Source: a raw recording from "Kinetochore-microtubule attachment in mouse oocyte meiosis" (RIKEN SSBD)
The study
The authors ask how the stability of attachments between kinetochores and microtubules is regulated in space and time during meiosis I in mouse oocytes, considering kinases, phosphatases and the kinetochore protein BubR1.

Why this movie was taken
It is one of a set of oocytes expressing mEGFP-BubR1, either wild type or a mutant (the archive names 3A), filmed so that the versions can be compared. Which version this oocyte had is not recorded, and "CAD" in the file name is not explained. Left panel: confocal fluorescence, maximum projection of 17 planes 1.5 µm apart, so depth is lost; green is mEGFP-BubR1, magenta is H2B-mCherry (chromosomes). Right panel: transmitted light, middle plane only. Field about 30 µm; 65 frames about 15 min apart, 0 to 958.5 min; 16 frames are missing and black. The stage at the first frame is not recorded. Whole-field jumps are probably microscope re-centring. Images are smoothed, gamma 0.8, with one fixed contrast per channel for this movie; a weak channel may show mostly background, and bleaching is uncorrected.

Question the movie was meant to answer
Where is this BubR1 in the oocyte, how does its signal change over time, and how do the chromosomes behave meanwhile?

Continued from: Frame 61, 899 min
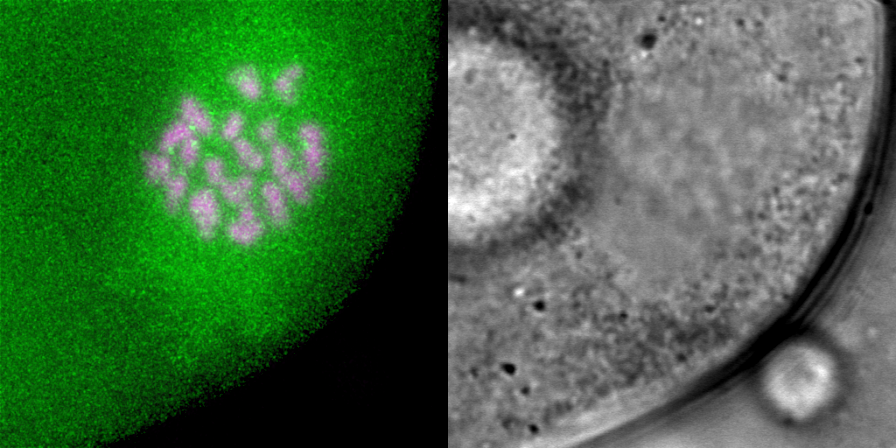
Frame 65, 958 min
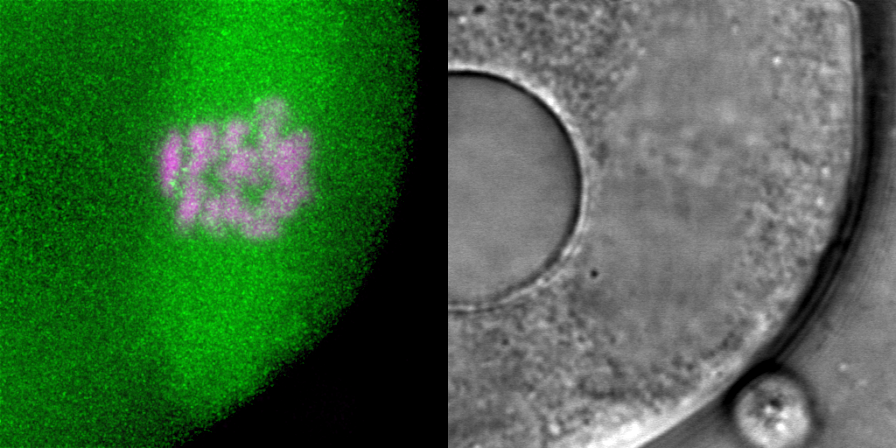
The oocyte ends the recording with its chromosomes drawn into a tighter, belt-like group and still no second anaphase. One dyad lags poleward at 914 and 929 min but has joined the group by 944 min. By 958 min the set is about 10 µm wide but only some 8 µm deep along the axis of the mEGFP-BubR1 lobes, down from roughly 12 µm, and many dyads lie parallel to that axis. The lobes and the granule-free zone now stretch to both sides of the belt, roughly alongside the nearest cortex. The spindle has probably tilted toward side view while alignment improved, which strengthens the metaphase II plate reading, though the belt is still broad.

BubR1 foci persist in a small cluster at one plate edge, clearest at 944 min, so clearance is incomplete. H2B is also brightest there; dimmer, perhaps deeper kinetochores could hide foci.

Overall, this BubR1 reached kinetochores in both divisions, left at anaphase I and returned. Homologues separated, but nothing here identifies wild type or mutant.

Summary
The oocyte links kinetochores to a spindle, corrects faulty attachments while chiasmata hold homologues together, then passes from its first division to a second metaphase without an intervening interphase. It began in prophase I with chromatin around the nucleolus. The nuclear envelope broke down by 30 min and condensed bivalents appeared by 45 min, with mEGFP-BubR1 foci on or beside them. Bivalents turned toward a common axis by 135 min and formed a broad belt by 315 min. The belt frayed between 359 and 434 min, suggesting unstable attachments. Homologues separated between 449 and 464 min, as kinetochore foci vanished, and a polar body was evident by 569 min. The retained chromosomes regained BubR1 by 539 min without a visible nucleus, formed a rosette by 584 min and a disc by 629 min. By 958 min they lay in a broad belt with no second anaphase, probably metaphase II arrest. Microtubules were unlabelled, so spindle behaviour is inferred from chromosomes, granule exclusion and diffuse BubR1.

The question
The movie answers this partly. It clearly shows BubR1 reaching kinetochores after envelope breakdown (foci at bivalent tips, 135 min), persisting through alignment but weakening from about 315 to 449 min, disappearing at anaphase I (464 min), returning by 539 min, often on inward-facing dyad ends (584 min), and fading from about 644 min, with a few foci left to 958 min. Human oocytes follow the same course up to its return (PMC5347135). A diffuse pool occupies the presumed spindle region. Overall signal rises from near background, probably through expression, so focus brightness is not a clean measure of loading. Chromosomes align slowly, separate and realign; equal segregation is plausible but unproven. The 3A form is a phospho-deficient BubR1 that lowers kinetochore PP2A-B56 (PMC12214816), which this movie does not report. Without the oocyte's identity or a matched comparison, it cannot show what the mutation does.

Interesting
First, the oocyte kept BubR1 on many aligned bivalents up to 449 min, though at roughly 60% of its peak focus brightness, but on only a few dyads in metaphase II without anaphase. Two other oocytes of the set, also of unrecorded version, show a similar return and decline. Attachments may stabilize more fully in meiosis II; yet human oocytes keep BUBR1 on kinetochores in metaphase II arrest (PMC5347135). I am moderately sure of the decline and unsure of its cause, since the surrounding haze is about three times stronger than at 449 min and could mask foci. Measuring BubR1 relative to a kinetochore marker, with cold-stable microtubules, would test it.

Second, the oocyte entered anaphase I within 15 min of a frame in which a body still lay poleward (449 min). Mouse meiosis I is known to proceed despite rare misaligned bivalents (PMC3898714), although here an end-on view could mislead. I am fairly unsure; Mad2 imaging with kinetochore tracking in 3D would help.

Third, the outer chromosome set had strong mEGFP-BubR1 around it at 464 min, and the polar body still held diffuse signal at 569 min, but by 584 min that signal was less than half as strong and by 659 min it was almost gone while H2B remained visible and scattered into clumps. BubR1 may be degraded there or leak out of a failing cell. I am moderately sure of the loss, though the polar body slid out of focus over the same interval and H2B dimmed too. An inert mEGFP control, a membrane-integrity dye and proteasome inhibition after extrusion would separate these.

